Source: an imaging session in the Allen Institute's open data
# When the mouse acts, half of its sparsely firing motor cortex cells go quiet

This mouse earned water on all 104 trials of a task meant to train a single neuron, and the neuron had little to do with it. Its resting glow was enough to bring the water spout to the mouth. The session therefore shows superficial motor cortex in an animal that only had to wait and lick.

That cortex had a clear organisation. A quarter of the recorded cells were active much of the time, and they surged together when the spout moved away or the mouse began to lick. The rest fired rarely. A quarter of those rare firers joined the surges. Half became four times quieter during them, and were most active about three seconds after the water. The neuron chosen for training was one of these.

## The circuit and the experiment

The upper layers of motor cortex contain excitatory pyramidal cells, most of which fire sparsely, and a minority of inhibitory interneurons, many of which fire at high rates. Both receive signals about touch, movement and arousal. A brain-computer interface asks whether this network can learn to drive one chosen member, the conditioned neuron. In published work with this task, mice roughly doubled that neuron's activity within 40 trials, while most neighbouring cells changed little (Daie and colleagues, 2026, bioRxiv preprint).

Here a male mouse, four and a half months old and five days into water restriction, sat head-fixed in a tube. A two-photon microscope imaged one plane of primary motor cortex 58 times a second. The plane lay 120 micrometres deep, near the top of layer 2/3. The mouse carried the gene-editing enzyme Cas9 and had received injections into the brain, but the records name neither the calcium indicator nor any edited gene. No cell has a known molecular identity.

Each trial began with the spout withdrawing, followed 0.18 seconds later by a tone. The spout then came back in thirteen steps, at a speed set by the brightness of the conditioned neuron. If it arrived within ten seconds, the next lick released water. The next trial followed 4 to 21 seconds later, after the neuron's signal had briefly dropped below the threshold for moving the spout. Licks were registered only when the tongue touched the spout, and not at all for about two seconds before each trial. The task lasted 21 minutes and was preceded by 81 seconds of imaging without a task.

The account below covers 91 active cells. Responses are given as a percentage of a cell's resting brightness. A transient is a brief flash of the calcium indicator, the sign of a spike or a short burst. All measurements come from this one session in one mouse.

## The conditioned neuron was not conditioned

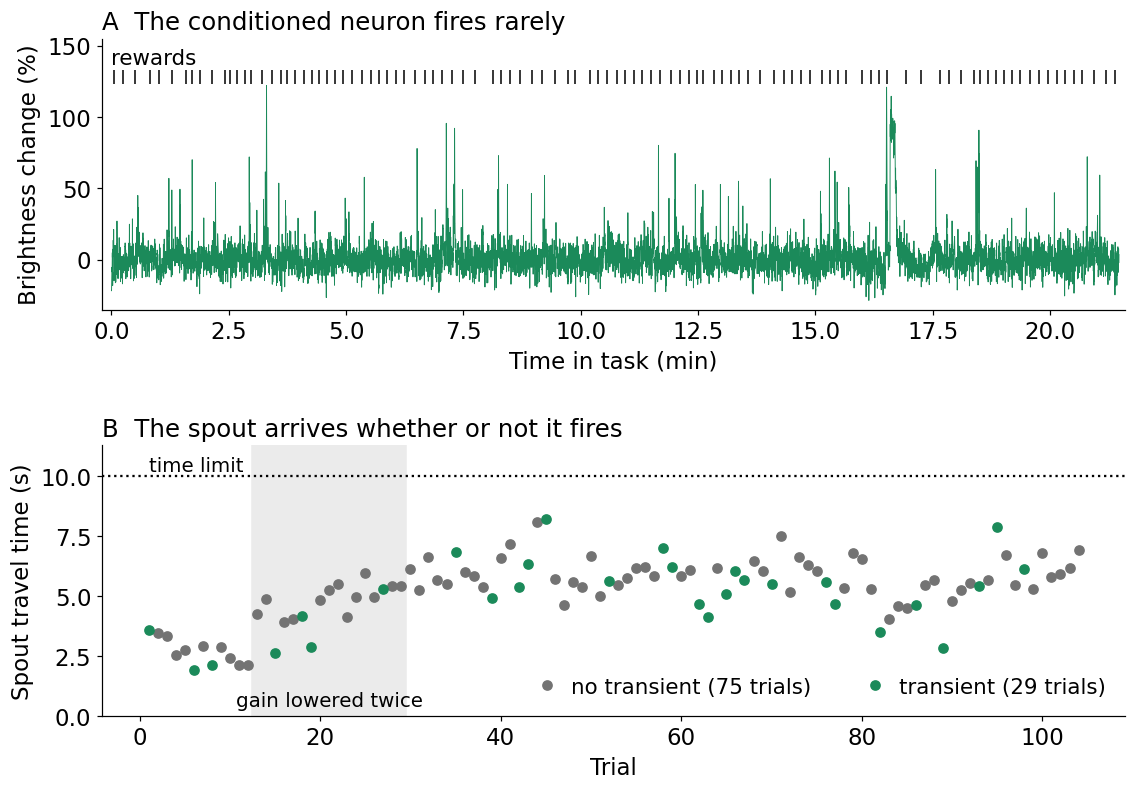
The conditioned neuron, together with an overlapping cell that contributed a few events, produced 82 transients and was detectably active for 2% of the session. The long plateau near 17 minutes in panel A belongs to that neighbour. Firing did not gather in the period when it could move the spout: 36 transients fell during the approach, where chance predicts 35. Nor did it grow. There were 43 transients in the first half of the session and 39 in the second.

On 75 of the 104 trials the spout completed its journey without any detectable transient. Evidently the threshold for moving it lay below the cell's resting signal most of the time. The experimenter lowered the gain twice, and the median journey lengthened from 2.7 seconds in the first twelve trials to 5.7 seconds from trial 30 onward. It showed no lasting improvement after that. At the final gain, journeys took 5.6 seconds with a transient and 5.8 seconds without, a difference within chance.

The link from cell to spout did work. The fastest journey at that gain, 2.8 seconds, coincided with a large burst in the conditioned neuron, and the next fastest, 3.5 seconds, with a burst in its overlapping neighbour. But an ordinary transient bought almost nothing and silence never cost a reward. The probable reason for the lack of learning is that reward carried almost no information about what the cell had done. The mouse itself remained engaged: on 89 trials its tongue reached the spout before water was available.

## A quarter of the cells rise and fall together

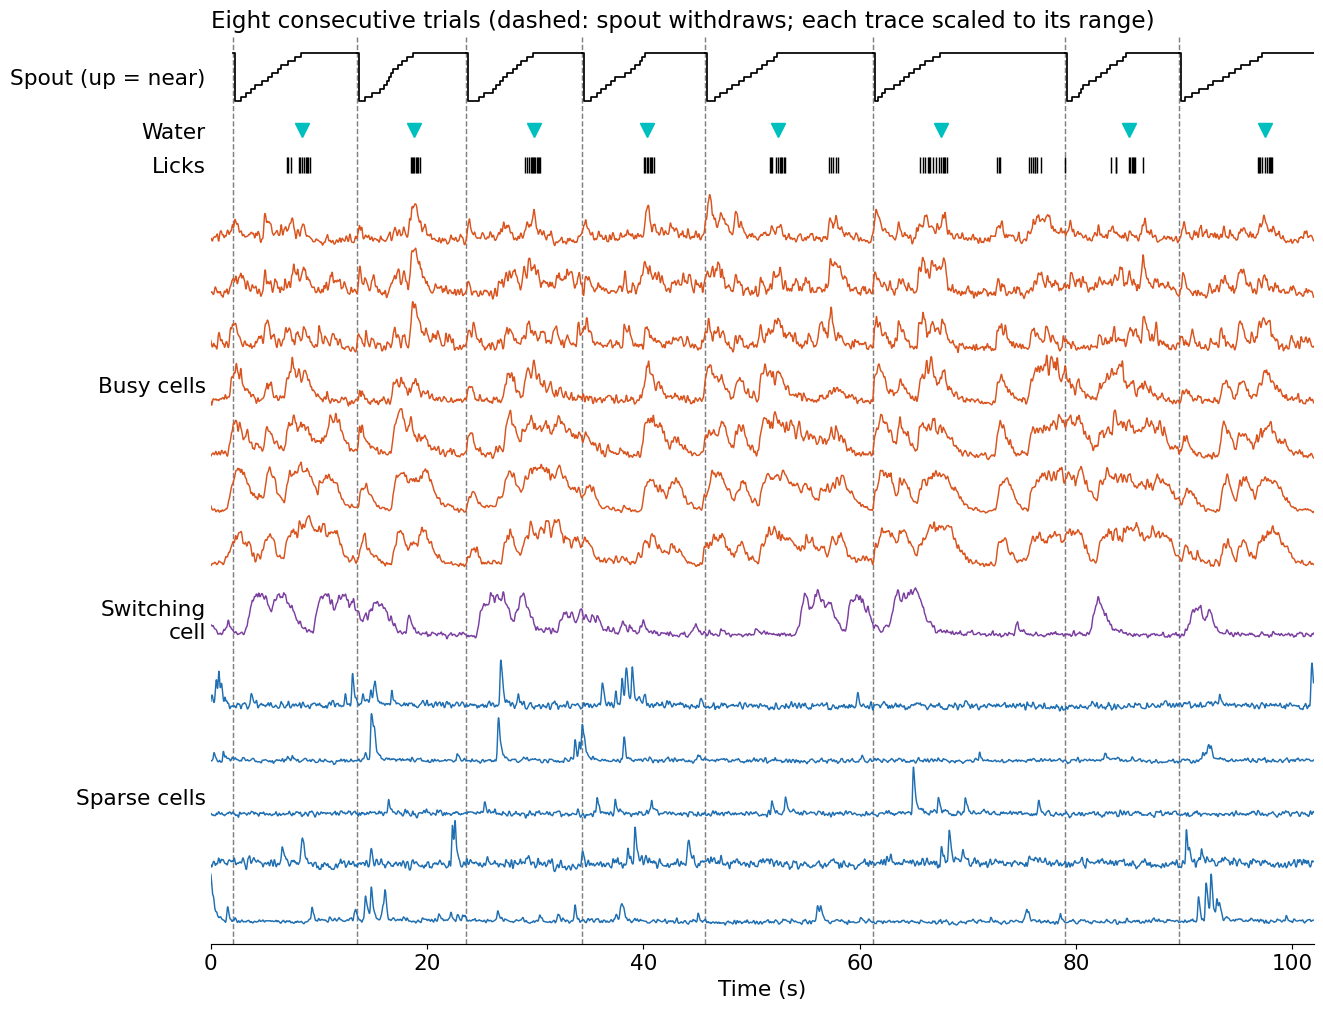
Twenty-three cells, here called busy cells, fluctuated continuously and stood clearly above their resting level for a median of 42% of the time. The other 68, the sparse cells, did so for 2% of the time. A typical sparse cell gave three transients a minute, each falling to half its height in about 0.1 seconds. A few cells lay between these extremes.

Busy cells shared their fluctuations. The median correlation between two of them was 0.35, against 0.02 between sparse cells, and a single common signal accounted for 42% of their variance. Cells on opposite sides of the field were as closely coupled as neighbours. Brightness does not explain the contrast, since the 23 brightest sparse cells were about as bright and had a correlation of only 0.03. Two busy cells stood apart: one dimmed whenever the others brightened, and one switched on and off. The other 21 are here called the ensemble.

The task did not create this ensemble. Before the first trial the busy cells already had a median correlation of 0.35, and largely the same pairs were most strongly coupled (rank correlation 0.67 between the two periods).

Continuous, shared activity is what one expects of inhibitory interneurons, which pool input from many sources. That identity is an inference from their behaviour. Their indifference to distance suggests a drive that covers the whole field, such as input from the thalamus, another cortical area or a neuromodulatory system.

## The spout's withdrawal excites them on nine trials in ten

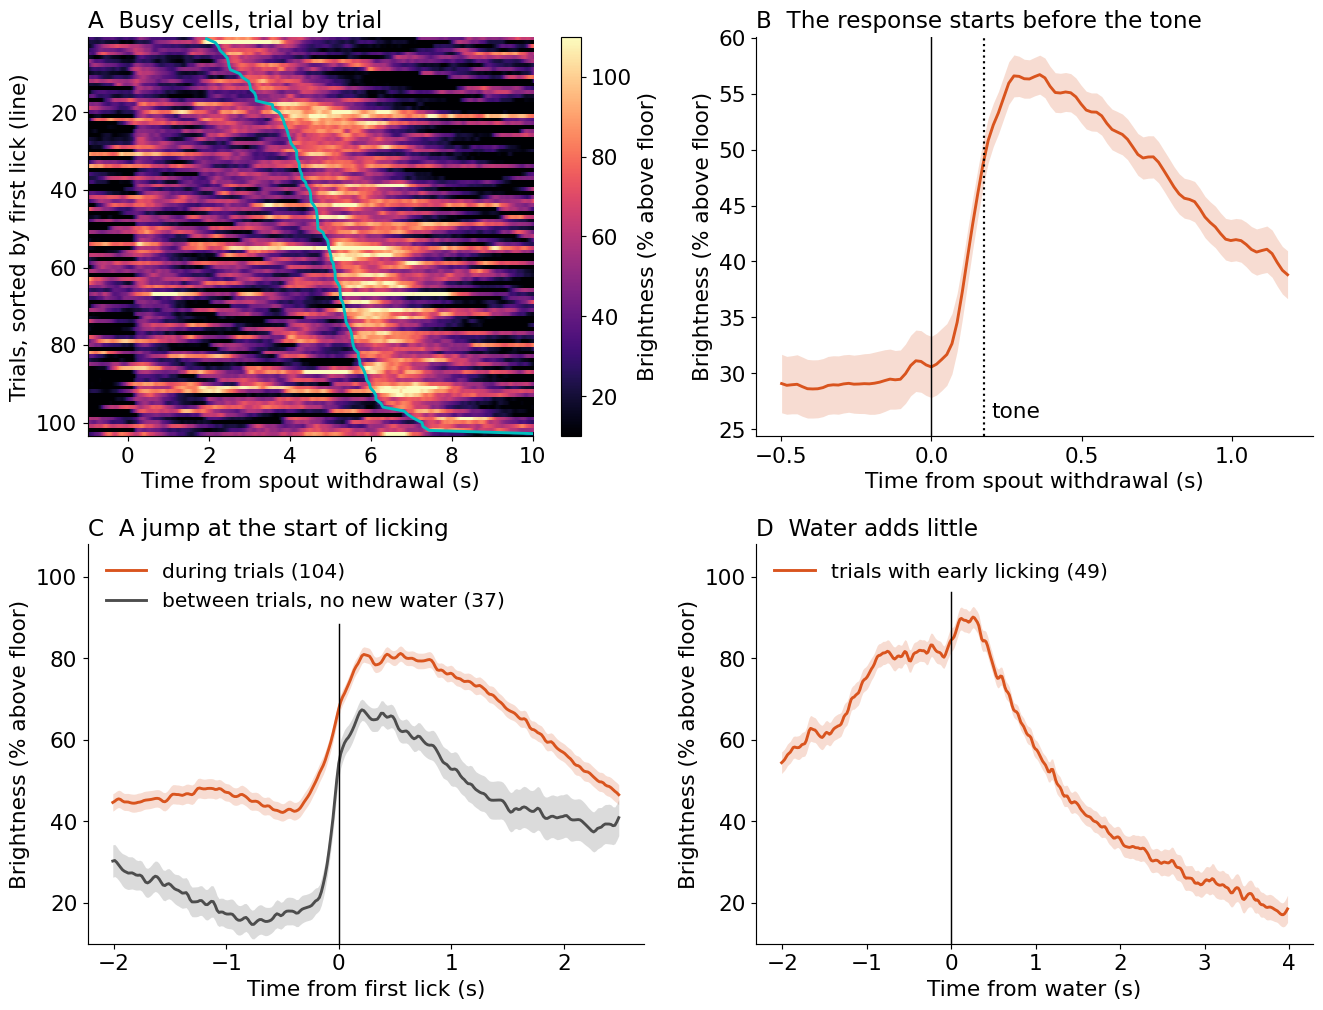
Nineteen of the 23 busy cells brightened when the spout withdrew, and the median response across busy cells was 17%. The ensemble rose on 94 of 103 withdrawals, failing mostly when it was already high. Its response began about 0.10 seconds after the spout started to move and was half complete by 0.14 seconds, before the tone sounded (panel B). The trigger was therefore the withdrawal itself, through its sound, its touch or the flinch it provoked.

The previous trial left little mark on this response. The ensemble rose by 22% when the last reward was less than seven seconds old and by 21% after longer waits, although it started from a higher level after the long waits. The duration of the previous approach made no detectable difference either. This looks like an alerting signal that is issued afresh on each trial. Repetition did not wear it down: its early part measured 20%, 20% and 25% in successive thirds of the session, and its later part grew from 12 to 32%. The response to licking grew too, but the focus drifted over the same minutes, so the growth need not reflect learning.

Individual cells had their own tempo. Among 18 prompt responders, the peak came between 0.19 and 0.79 seconds after withdrawal. Cells that were slow here were also slow to subside after water, where the time to fall halfway ranged from 0.45 to 2.7 seconds (rank correlation about 0.6). The ensemble may contain several interneuron types. The slow cells also tended to be larger, however, so differences in how they clear calcium could produce the same spread.

## They jump just before the tongue lands

While the spout approached, the ensemble held an intermediate level, about 40 to 50% above its floor, and climbed only slightly. It then jumped at the first lick, whether that was two seconds into the trial or seven (panels A and C). Nineteen busy cells took part, and the ensemble rose on 102 of 104 trials, by 34% on average.

The rise began about 0.24 seconds before the tongue first touched the spout and was nearly two-thirds complete at contact. Licks that fell short may have lengthened this lead, since it was only 0.15 seconds between trials, when the spout was already within reach. Touch on the tongue cannot have started the rise, although the opening of the jaw could have. On held-out trials, the timing of the first lick explained 24% of the ensemble's variance during the approach. Spout position explained 13% and elapsed time 8%, and position added nothing once licking was known.

Water mattered much less than the act of licking. Between trials the mouse made 37 bouts of licks that released no water, and the ensemble rose on all 37, by 47% from a lower start. On the 49 trials when licking had begun at least 0.8 seconds before the water, its delivery added only 6% to an already high level (panel D), with ten busy cells brightening and five dimming. Licking quickened and the tissue shifted at the same moment, so even that increment need not be a response to reward. Licking stopped about 0.6 seconds after the water, and within three to four seconds the ensemble was at the low point of its cycle.

The main jump was not an effect of the brain shifting under the microscope. In three busy cells also measured in a red reference channel, the calcium signal rose by 10 to 42% at the first lick while the red signal changed by about 1% or less. The surrounding mesh of axons and dendrites brightened by only 1%. Discounting everything that varied with tissue movement halved the response but left it reliable in 19 cells.

Licking may not be their only trigger. The cells that responded most to licking also responded most to withdrawal (correlation 0.82). Of 292 large surges, 116 accompanied licks, 55 accompanied withdrawal and 121 had neither explanation. But almost all the unexplained surges came while the spout was still on its way or licks were not being recorded. Between trials, when a lick could be registered, 34 of 36 surges came with one. The ensemble could therefore carry a general signal that the animal is starting to act, or a narrower one tied to movements of the mouth.

Other work offers two candidates. In mouse premotor cortex, fast-spiking interneurons fire earlier than pyramidal cells before licking, and most increase their firing whatever the movement (Giordano and colleagues, 2023, Journal of Neuroscience). Interneurons that contain the peptide VIP follow arousal and are recruited across the cortex by reward and punishment during early learning (Szadai and colleagues, 2022, eLife). The weak average response to water here fits the first description better. But this water was entirely predictable, which might also mute a true reward signal.

## Sparse cells divide two to one against the ensemble

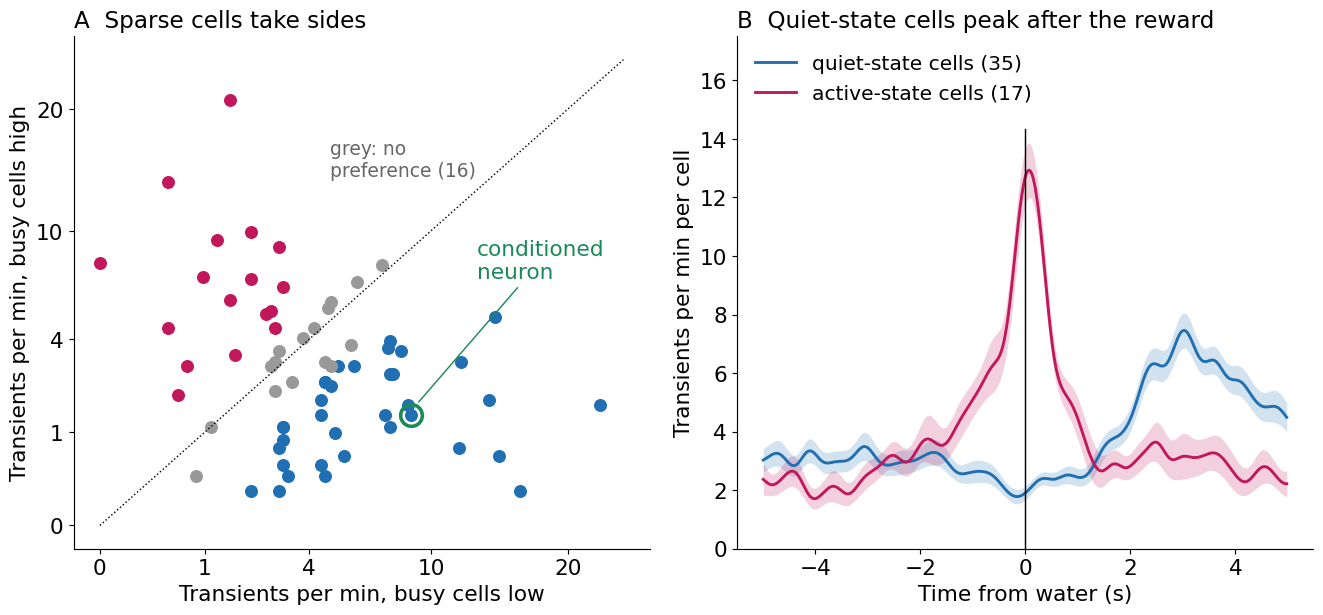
Although the sparse cells were barely correlated with one another, 52 of the 68 depended reliably on the state of the busy ensemble. Thirty-five preferred the quiet state. They gave 7.3 transients a minute during the third of the session when the ensemble was lowest, and 1.7 during the third when it was highest. Seventeen did the reverse, going from 1.6 to 7.3 a minute. Because the two groups partly cancelled, the average over all sparse cells fell only from about 5 to 3.6 a minute. The larger change was in which cells were firing.

The preferences were stable. Quiet-state cells identified in the first half of the session kept a fivefold preference in the second half, and active-state cells kept a fourfold one. The division survived discounting tissue movement and did not depend on light from surrounding processes. The two kinds were intermingled, with a weak tendency for active-state cells to lie towards one side of the field.

Over a trial, the groups took turns. Active-state cells peaked at 13 transients a minute as the water arrived, just when quiet-state cells reached their minimum. They did not need the water, since unrewarded licking drove them to about 12 a minute. Quiet-state cells climbed to 7.5 a minute three seconds after the water. This late peak could be mistaken for a delayed reward response, but most of it needs no such explanation. The low level of the ensemble at that moment predicts 5.7 transients a minute, against 6.7 observed over the same interval.

The events that raised the ensemble lowered the quiet-state cells. Withdrawal of the spout cut their rate from 5.0 to 2.2 a minute, and unrewarded licking cut it from 6.0 to 1.5. Even before the task began, they gave 92 transients when the ensemble was low and 19 when it was high. The active-state cells did not show their preference in that period, giving 14 and 6. They may need something the task supplies, such as input specific to licking, but so few events cannot settle it.

A plausible mechanism is that action brings broad inhibition together with selective excitation. Pyramidal cells that receive the excitation break through, and the rest are held down until the inhibition lifts. This is a hypothesis. A common change in arousal could drive the two populations in opposite directions without either acting on the other.

## The chosen neuron belonged to the quiet side

The conditioned neuron was a typical quiet-state cell. It gave 8.8 transients a minute when the ensemble was low and 1.4 when it was high. During 161 seconds of licking around the rewards it fired twice. During 496 seconds of rest between trials it fired 49 times, a roughly eightfold higher rate. While the mouse waited for the spout, before licking, the cell fired at nearly its resting rate (5.1 against 5.9 a minute).

Its lull thus came with licking and drinking, not with the run-up to reward. Over all trials it gave ten transients in the last second before the water, about its usual rate and mostly ahead of the first lick, and none in the second after. One guess is that, had the threshold been stricter, more vigorous movement would have been the wrong strategy for this neuron, and keeping still might have worked. How hard a neuron is to condition may depend on which side of this division it starts from. One session with an ineffective threshold cannot test that.

## One cell behaves like a switch

One busy cell, shown in purple among the example traces, ignored the common rhythm. It alternated between a dim state and a state three times brighter, spending little time in between. It was on for 45% of the task, in 134 episodes with a median length of 3.0 seconds. The longest lasted 25 seconds.

Licking tended to turn it off. When the cell was on just before a trial's first lick, it was off 1.2 seconds afterwards on 33 of 63 occasions, about twice the chance rate of 25%. Withdrawal of the spout did not have this effect (8 of 39), even though it also excited the ensemble. Instead, the cell switched on between 0.5 and 1.7 seconds after withdrawal on 23 occasions, where chance predicts 13.

Its readiness to switch also changed over minutes. It was on for 61% of the period before the task, then stayed off for the first 58 seconds of the task. It was on for 69% of the time during trials 13 to 57 and for 32% afterwards, a decline that coincided with a 10% dimming of the whole image. One guess is that this is an interneuron capable of sustained firing, which is interrupted by strong surges in its neighbours and restarts as they subside. Saturation of the indicator could make its bright state look flatter than its firing really is.

## What the session adds

In this patch of motor cortex, the largest changes in activity followed the alternation between acting and resting. A coupled minority of cells marked nearly every bout of licking, beginning 0.15 to 0.24 seconds before the tongue landed. Most sparse cells had a fixed place on one side of that alternation or the other, and the larger group fired at rest. The coupled ensemble and its opposition to that group were both present before the first trial.

Three things remain open: whether the busy cells are inhibitory, whether they cause the silence of their neighbours, and whether they follow the mouth, movement in general or the arousal that comes with it. The mouse could not run, and no measure of its pupil, whiskers or limbs was available. The fractions also describe only cells active enough to be detected. Many visible cell bodies were not among them, so busy cells probably make up well under a quarter of the whole population.

